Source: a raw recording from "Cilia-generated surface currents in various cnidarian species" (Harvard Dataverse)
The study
Live cnidarians of many groups (corals, anemones, octocorals, hydrozoans, jellyfish and others) were filmed after a concentrated suspension of fluorescent beads was applied, to trace any water movement along the body surface. There are usually three specimens or colonies per species; no treatments or controls are recorded.

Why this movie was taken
It is one of three colony recordings of Diploria labyrinthiformis, a brain coral with tissue over skeletal ridges and valleys; this is colony #2. Beads (63-75 µm) are the bright dots, clumps or clouds, and discs when out of focus. Colour camera, red fluorescence lighting; no tissue stain is recorded and cilia are not labelled. The round black border is the edge of the optics. The colony's orientation and the time of bead application are unknown. The excerpt has 300 frames, 0.1001 s apart, from 33.0 to 62.9 s of a 107 s video (one frame in 3 kept, shrunk 4.5x, margins cropped), overlapping the part the authors tracked; about 18 µm/pixel (inferred). Sinking, leftover flow from application, the animal's own movements or ciliary currents can all move beads, and mucus can hold them; whole-view shifts and focus or brightness changes can come from the camera or operator.

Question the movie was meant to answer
Do beads move over the colony surface, and if so where, in which direction and how fast?

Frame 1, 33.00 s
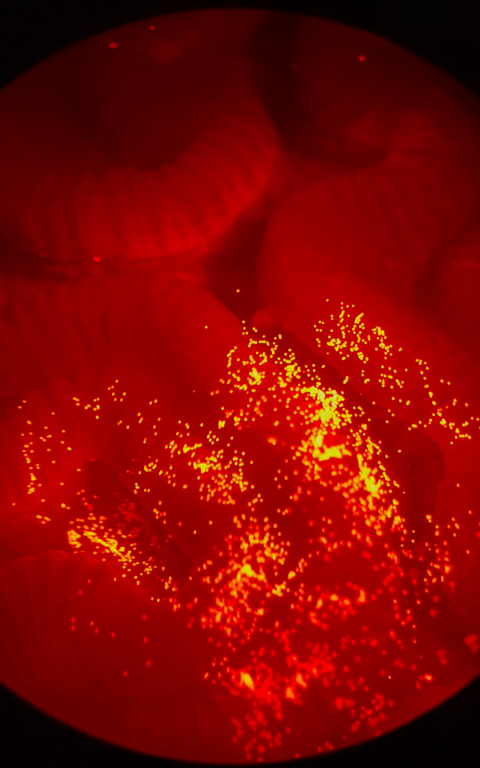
Diploria labyrinthiformis builds a continuous sheet of polyp tissue over its skeleton, with mouths strung along meandering valleys that are separated by ridges. In this species a groove also runs along the ridge crests, so the dark furrows here could be valley floors or crest grooves. The fine parallel ribs on the flanks mark septa beneath thin tissue, and no extended tentacles are evident, so the polyps are probably contracted. The tissue glow may include chlorophyll fluorescence from algal symbionts, but that is a guess, since the lighting is also red.

In other corals, the ectoderm carries beating cilia and secretes mucus; together they move water, shed sediment and carry particles toward or away from mouths. The beads test whether such transport occurs here, although each is far larger than a cilium is long, so it reports the flow or mucus that carries it.

At this moment the load is very uneven: dense clumps and bands lie along flanks and furrow margins, while the upper ridges are almost bare. Uneven application, settling, mucus trapping or earlier transport could each explain this. Sharp beads beside blurred ones lie at different depths, some on the relief and others perhaps suspended. One frame cannot reveal motion, so ciliary flow remains untested.

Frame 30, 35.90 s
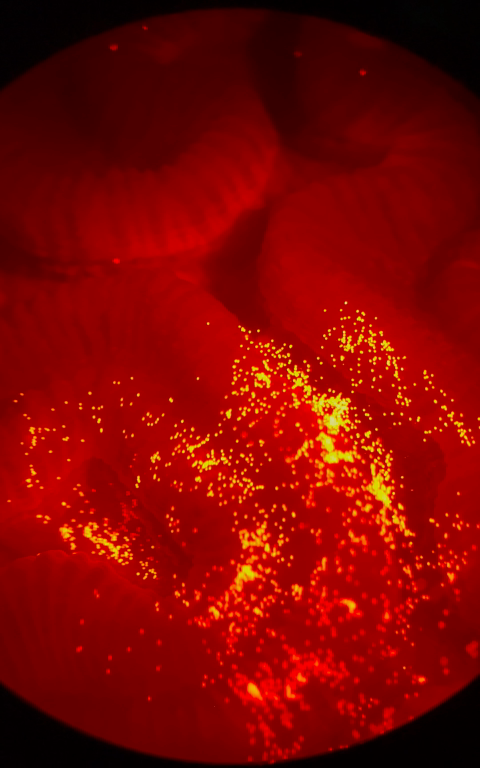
Water or mucus is carrying beads across this colony, and their motion is not simply a shift of the view. The ridges and septal ribs hold still, so tissue contraction is not visibly driving it. Neighbouring patches travel differently: the dense band beside the long diagonal furrow slides mainly along it and slightly toward it at about 60-80 µm/s, the clump beside the smaller furrow shifts the opposite way at only about 35 µm/s, and parts of the central flank barely advance. One isolated bead follows a furrow between upper ridges at roughly 140 µm/s.

A faint, strongly blurred object meanwhile crosses a far upper ridge roughly opposite to the band, at about 500-650 µm/s, so water well out of the focal plane, probably above the tissue, moves differently and faster.

Steady local directions fit ciliary currents over the ectoderm, but residual swirl or sinking over relief could also produce them. Deeper in the load, a loose bead string gathers into a compact clump, perhaps through mucus or converging flow, though overlap at different depths could mimic this. No bead is seen entering a mouth, so feeding and cleaning remain indistinguishable.

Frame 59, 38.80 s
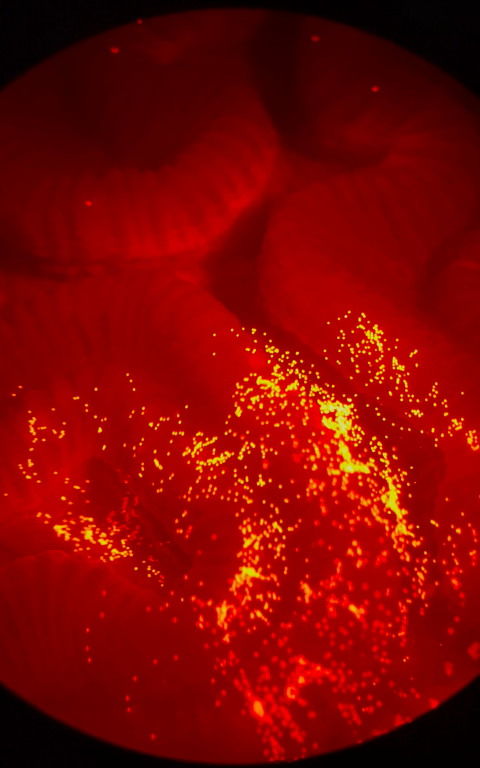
Water over this brain coral keeps carrying beads in different directions, and transport is faster across an upper ridge than within its furrow. The isolated bead noted earlier leaves the furrow and crosses the ribbed flank, speeding up from about 280 to 650 µm/s. It may have risen out of slow water near the tissue into faster flow above, so steady surface cilia alone need not explain it. Nearby, one bead hardly moves, perhaps stuck in mucus, while two beads farther along diverge at about 130-145 µm/s. Blurred objects over the opposite upper ridge still travel the other way, at about 550-700 µm/s.

In the main load, the band slides along the long furrow more than toward it, its bright parts at about 40-60 µm/s and single beads near 85. The patch on the opposite flank moves the same general way, so the two sides do not converge on the furrow. The clump by the smaller furrow drifts oppositely, and one deep bright clump slides outward at about 100 µm/s while another beside it stays put. This spreading fits ciliary clearance, but also a settling plume or leftover flow. The ridges stay still, and no bead visibly enters a mouth.

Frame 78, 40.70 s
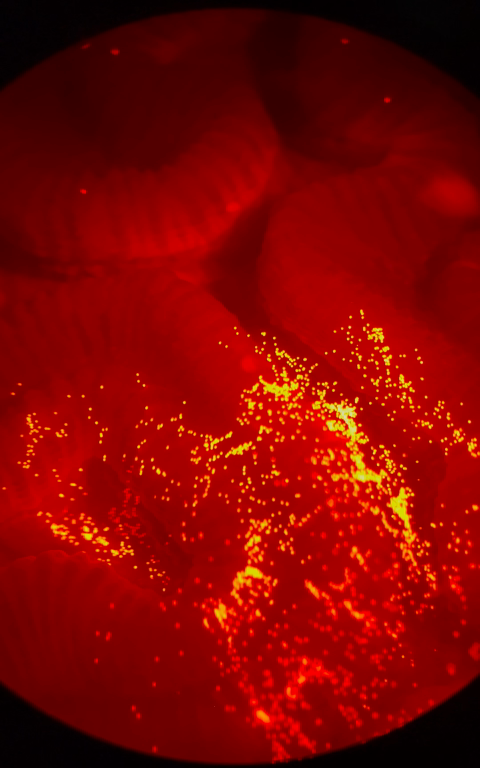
Flow on the upper ridge has let go of its fastest bead: the one that climbed out of the furrow slows from about 500 to under 50 µm/s within a second and halts on the ribbed flank, probably touching tissue or mucus or dropping into slower water.

The band keeps sliding along the long furrow, its bright parts at about 65-80 µm/s and single beads near 110, with the opposite flank's patch moving the same general way, while ridges and septa hold still. On the central flank, one compact clump stretches into an oblique streak, and beads near the band's inner edge line up in strings. Neighbouring water layers moving at different speeds could draw them out, as could mucus strands, which are not visible themselves.

Water motion probably differs with height. A large, strongly blurred object, perhaps an aggregate well above the tissue, enters over the upper flank and travels roughly opposite to the dense band at about 450 µm/s, the same way as fainter ones before it. Return flow above a ciliary current could do this, but so could leftover swirl. Other beads on the upper ridges move at about 150-290 µm/s while one stays put.

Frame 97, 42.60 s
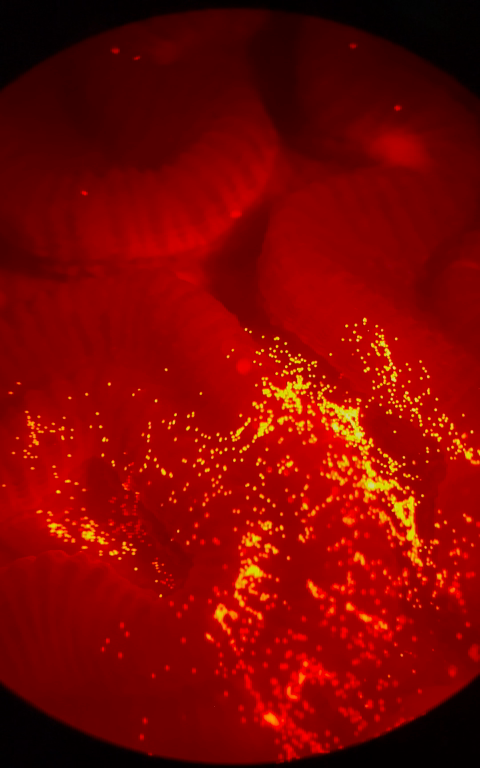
Transport over the colony stays steady and local. The dense band keeps sliding along the long furrow at about 55-95 µm/s, and the patch on the opposite flank moves the same way at about 120 µm/s. The central clump's core barely moves and the ridges hold still. On the inner flank, the oblique bead strings close in on the trailing end of the band at roughly 200-310 µm/s. At the same place other beads cross these strings, heading downslope along the furrow at about 150 µm/s; two directions at one spot mean that flow probably differs with height above the tissue.

On an upper ridge, one bead travels at about 450-550 µm/s past another that stays put, and the bead that halted on the ribbed flank is still there. The resting beads are probably on tissue or held by mucus. The blurred object keeps crossing the upper flank, at about 650-700 µm/s. Both fit faster flow away from the surface. In black corals, near-surface flow attributed to cilia averages about 270-340 µm/s and approaches 540 µm/s (PMC13319206), so bead speeds here cannot exclude either cilia or leftover swirl. No bead visibly enters a mouth.

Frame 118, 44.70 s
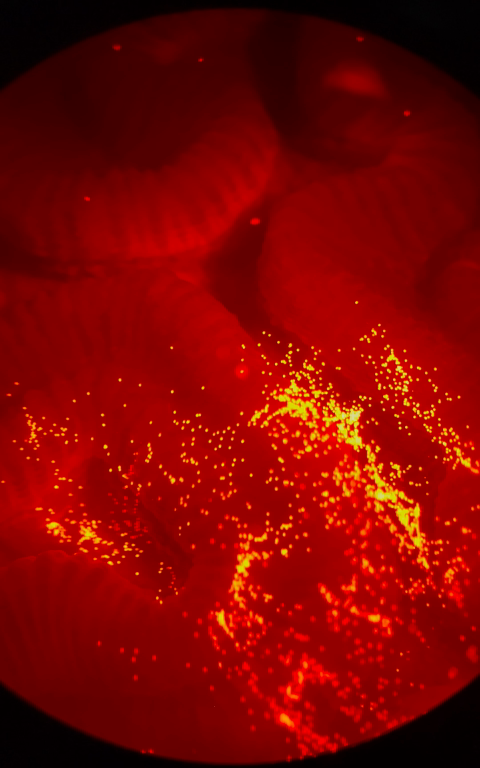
Water or mucus above the colony is now pulling the bead load apart. The core of the central clump's upper part slides away from the long furrow at about 90 µm/s and its lower end barely moves, while its topmost beads stream toward the band at about 100 µm/s, so the clump bends into an arc. The deeper clumps facing it move away at about 80 µm/s, and the bead-poor gap between them widens from roughly 0.8 to 1.2 mm. Ciliary currents running outward on either side of a ridge could do this, as could water descending and spreading, or a settling plume; vertical flow is not resolved here. The clump narrows into a strand, as unequal flow or mucus tethering would produce.

On the upper ridges, one bead pulls away from its resting neighbour at about 560 µm/s, and another leaves a ridge margin and crosses the adjoining furrow at about 160 µm/s without visibly dropping in. The bead that had halted on the ribbed flank starts back down it at about 50 µm/s, so it was not firmly held. The blurred object keeps its fast course. The tissue stays still, so contraction remains an unlikely driver.

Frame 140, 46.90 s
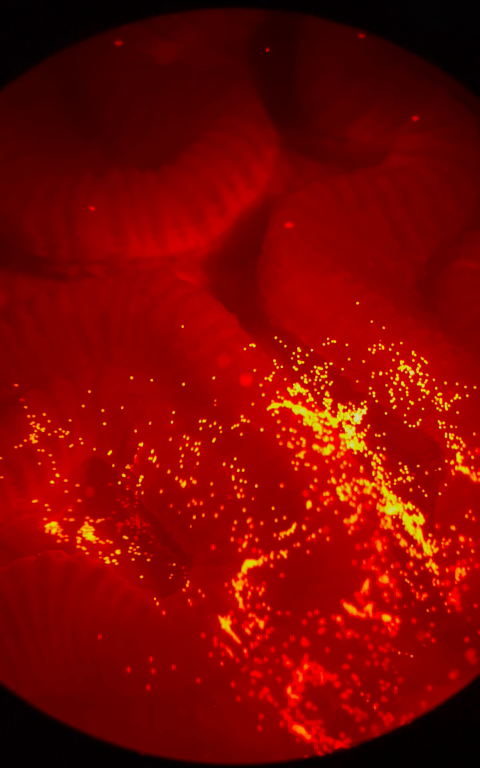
Beads are gathering into narrow lines while the space between them empties, as expected if water converges in some places and spreads in others. The band's trailing end closes in at about 160-260 µm/s, while its bright knot beside the long furrow advances only about 50 µm/s and the lower part about 80 µm/s, so its upper part narrows. A short string leaves the nearly stationary central clump toward the band at about 270 µm/s, compacting as it goes. The facing clumps retreat, widening the gap to about 1.6 mm. Where water converges it must rise or sink, while beads may stay behind; mucus could also bind them. Cilia, a spreading plume or leftover swirl could each supply this flow.

On the upper ridges, one bead has crossed the furrow onto the next flank at about 270 µm/s, and another crosses a separate furrow at about 550 µm/s. Neither visibly drops in, so these furrows are not capturing those beads. The bead that had stalled on the ribbed flank now moves back toward its furrow at about 90 µm/s. The blurred object leaves at roughly 700-850 µm/s.

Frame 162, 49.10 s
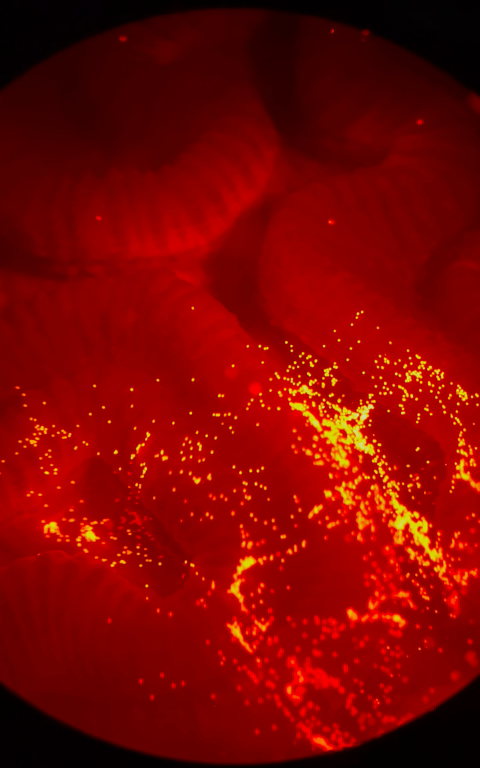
Flow across the colony keeps stretching the bead load, and the strain has shifted. The bowed upper part of the central clump now hardly moves, while the streak below it pulls away at about 90 µm/s, opening a break between them. Unequal flow would do this, as would one part resting on tissue or held by mucus. The short string still closes on the dense band at about 260 µm/s, and the band's trailing end still outpaces its bright knot (about 150 versus 50 µm/s), so convergence there persists. Within the smaller furrow, dim beads cross toward its far wall at about 70 µm/s, while the clumps on its near side creep at under 20 µm/s, perhaps settled or mucus-bound.

A blurred bead beside the band travels with it at about 110 µm/s, unlike the much more blurred objects over the upper ridges, so any opposing flow must lie higher or elsewhere.

On the upper ridges, both furrow-crossing beads continue, one gaining speed to about 345 µm/s and the other holding about 550 µm/s, and a bead long at rest begins to drift at about 50 µm/s. The tissue stays still, and ciliary flow remains unseparated from leftover swirl.

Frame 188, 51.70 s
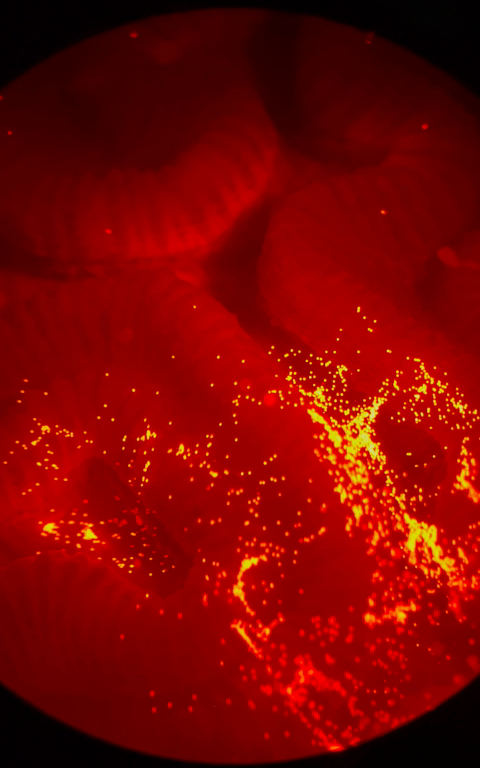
Water or mucus continues to sweep beads into the dense band, and one delivery is now complete: the compact string that left the central flank reaches the band's inner edge and becomes part of it. A looser string follows at about 140-200 µm/s. The band's trailing end still outpaces its knot beside the long furrow, so the band compacts. Continued flow toward a slower zone would do this; mucus could help hold the beads.

The bowed central clump stays almost still and keeps its shape, as resting on tissue or mucus tethering would allow. Facing clumps retreat at about 90-130 µm/s, enlarging the gap.

Fast opposing flow recurs over the upper ridges: one blurred object crosses the far flank at about 550-700 µm/s, and another then enters nearer the load at about 450-480 µm/s. An in-focus bead on that same flank moves the other way at a steady 370 µm/s. Opposite directions little more than a millimetre apart, sharp against blurred, support a surface current beneath a different flow above, while the blurred bead beside the dense band still travels with that band. The ridges stay still; cilia and residual swirl both remain possible.

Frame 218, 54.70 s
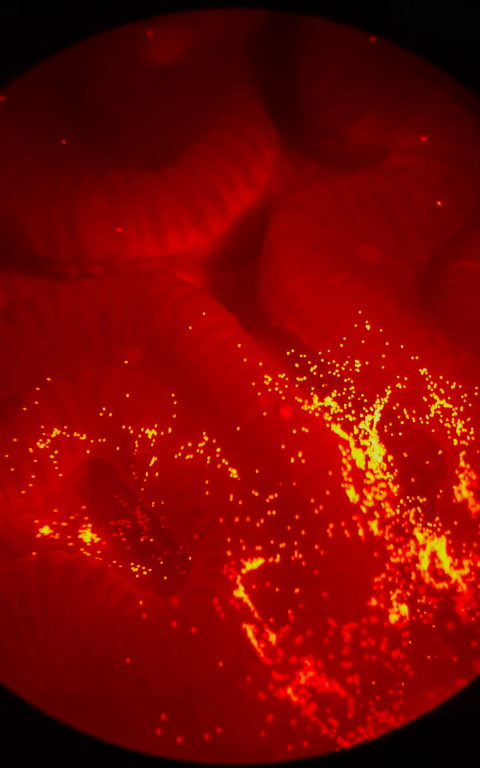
Water is still converging on the dense band, whose front hardly moves into the dark depression. Its bright part instead slides along the rim at about 80 µm/s while the trailing side closes at about 130-180 µm/s, so the band narrows. Flow may turn or change height at this margin; contact with tissue or mucus could also hold the beads at the rim. The depression stays almost bead-free, so capture by a mouth is not evident.

One facing clump compacts from roughly 0.9 to 0.35 mm as its trailing end moves in at about 150 µm/s. The lower knot advances at about 90 µm/s and opens into a loop, as uneven flow or partly mucus-bound beads would allow. The bowed central clump stays put while the streak below slides sideways, so their break no longer clearly widens.

On the upper ridges, two in-focus beads cover about 340 µm/s. The opposing blurred object holds about 480 µm/s and passes within a millimetre of one of them, and a more blurred one crosses another ridge at nearly 800 µm/s, again the opposing way. The ridges remain still, and cilia and residual swirl remain inseparable.

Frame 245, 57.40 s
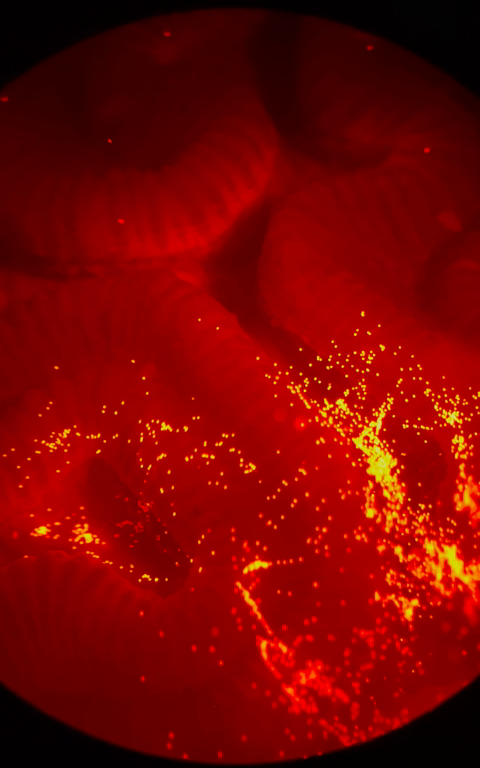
Beads now leave the smaller furrow faster than they are replaced. They fan across its floor at about 85 µm/s, pass its far wall and climb the adjoining flank, and roughly a quarter fewer lie inside than at the start of the interval. Outward ciliary transport would clear a furrow like this, though rising or leftover flow could too.

Flow is also tearing the bowed central clump at its bend, the part that had stayed put. Its upper arm creeps toward the dense band at about 45 µm/s, trailing into a row of single beads, while the streak below slides the other way at roughly 100 µm/s. That streak thins into a straight thread and reaches the pieces below. A mucus thread would hold beads in line like this, but stretching flow could also align them.

The dense band keeps compacting: its trailing lobe closes at about 150-220 µm/s and its bright knot shifts about 95 µm/s along the dark depression's margin and not into it, with no sign of capture. The loop in the lower knot closes up again.

On the upper ridges, beads drift at 60-310 µm/s, and another blurred object enters travelling opposite to the band.

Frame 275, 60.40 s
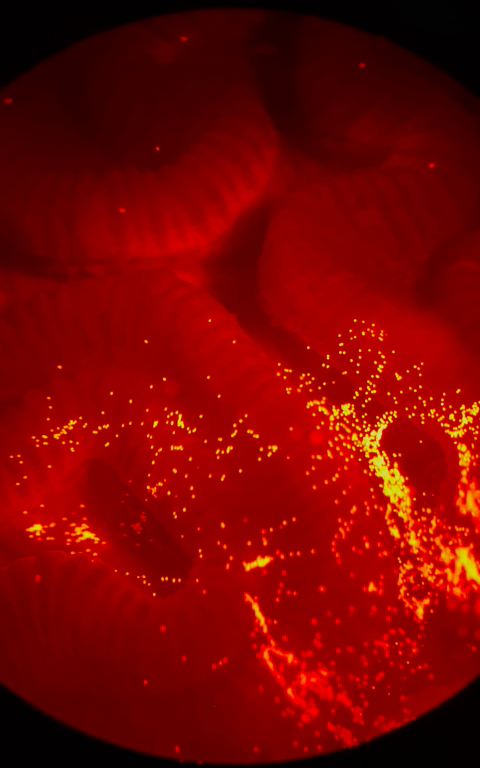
Flow keeps emptying the smaller furrow and steers the dense band around the dark depression. Dim beads move across the furrow at about 80 µm/s and stream up its far flank, leaving roughly a third fewer inside. The band's bright knot slides along the depression's rim at about 100 µm/s, and its upper end bends into an arc, while the patch on the far side lines the opposite margin. The beads therefore outline a nearly empty depression, with only a few stray beads over it. Water diverted by the relief, or rising and spreading from the depression, could do this; mucus or contact at the rim could also hold beads. If either furrow is a valley containing mouths, no feeding capture is evident.

The central clump has torn at its bend: its upper arm nearly halts, while the streak pulls away at about 90 µm/s, widening the gap from about 0.25 to 0.45 mm. Between the lower knot and the facing clump, scattered beads spread into an open ring.

A bead on an upper ridge keeps a steady 290 µm/s, but others manage only 60-110 µm/s. The ridges stay still. Persistent local directions fit ciliary transport, but without a control, leftover swirl remains possible.

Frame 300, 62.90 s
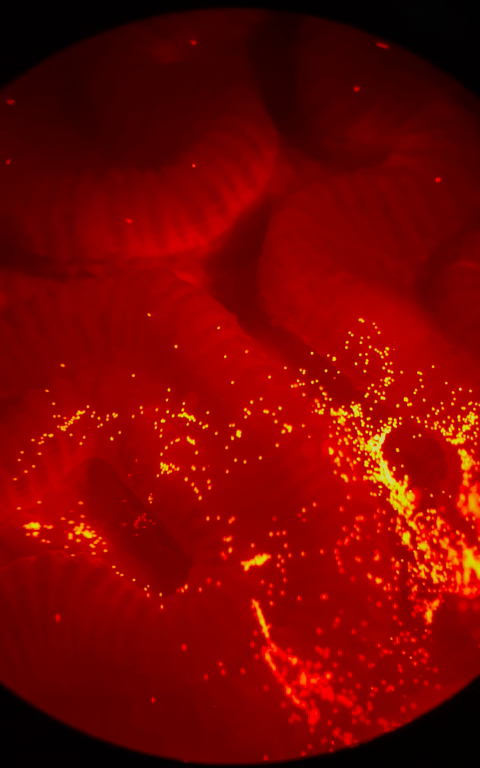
Water or mucus is still moving beads out of the smaller furrow, up its flank and over the ridge. A loose string covers about 140 µm/s, two separate beads about 230 µm/s, and beads at the furrow's far wall climb at about 120-190 µm/s, while clumps on its near side creep at only 10-30 µm/s. Fewer than half the beads it held at 54 s remain. A few dim ones on its floor barely move, so some may have settled in sheltered water or mucus; entry into a mouth is not visible.

The dense band keeps hugging the nearly empty depression, its bright part sliding along the rim at about 80-90 µm/s. The torn central clump's upper piece has stopped, while the streak recedes at about 50-70 µm/s, widening the gap to roughly 0.6 mm. On the upper ridges, one bead holds about 290 µm/s and others manage 70-210 µm/s.

Bead transport over this colony is thus persistent and place-dependent with no visible tissue movement. That fits ciliary currents with mucus, but residual swirl and settling remain unexcluded.

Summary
*Diploria labyrinthiformis* covers its skeleton with a sheet of polyp tissue. Most stony corals carry surface cilia thought to move particles toward or away from mouths (PMC7200650); neither cilia nor mucus is visible here. Water, perhaps with mucus, carried beads throughout the excerpt while ridges and septa held still, so visible contraction was not driving it.

From 33 to 47 s, a dense band slid along the long furrow, and slightly toward it, at about 40-110 µm/s, while clumps beside the smaller furrow crept the other way at under 50 µm/s. From about 43 s the central clump and facing clumps separated, opening a bead-poor gap about 1.6 mm wide by 46.9 s; stray beads partly refilled it by 57.4 s. Strings of beads joined the band, which narrowed and slid along the rim of a dark depression without entering it (51.7-62.9 s). The central clump tore at about 55 s. From about 54 s beads left the smaller furrow over its far wall, and fewer than half remained by 62.9 s. Isolated beads crossed upper ridges at about 20-650 µm/s, and two that had halted later moved again. No bead was seen entering a mouth.

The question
Partly answered. Beads clearly move relative to the still colony: compare 33.0, 40.7, 46.9, 54.7 and 62.9 s. Most of the load travels at roughly 50-300 µm/s (median near 80); isolated beads reach about 650 µm/s and blurred objects about 850 µm/s. Direction depends on place: mainly along the long furrow on both its flanks, out of the smaller furrow and up its far flank, and around the dark depression. It probably also depends on height: over the upper ridges, strongly blurred objects mostly move roughly opposite to the band throughout, and to some in-focus beads below them. Some beads barely move.

The cause is not resolved. Persistent local directions fit ciliary transport, but application swirl, sinking and mucus could contribute, and bead height is unknown. Recordings of two other colonies also mix varied local paths with fast blurred streaks, but none is a control with cilia stopped. Speeds are projected and depend on an inferred scale.

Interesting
1. The smaller furrow empties while the dark depression stays bead-poor, with beads around both margins at 62.9 s. Tracked beads left the furrow about five times as often as they entered it. Outward ciliary flow could keep it clear, or rising water could. The clearing is clear; the cause is uncertain. Map mouths, then track beads in side view on live colonies, with cilia beating and arrested, and on bare skeletons.

2. Sharp and strongly blurred objects move in opposite directions about a millimetre apart (49-55 s). A surface current beneath a return flow could do this, as could leftover swirl in the chamber. I am confident of the difference but not of the heights. Three-dimensional tracking and repeat applications would show whether the layers persist.

3. The central clump holds still, thins and tears (49.1-62.9 s), and its pieces stay compact. Mucus may bind the beads, but stretching flow could align them. I have moderate confidence in binding. Mucus staining and mucolytic treatment, with cilia still beating, would test it.

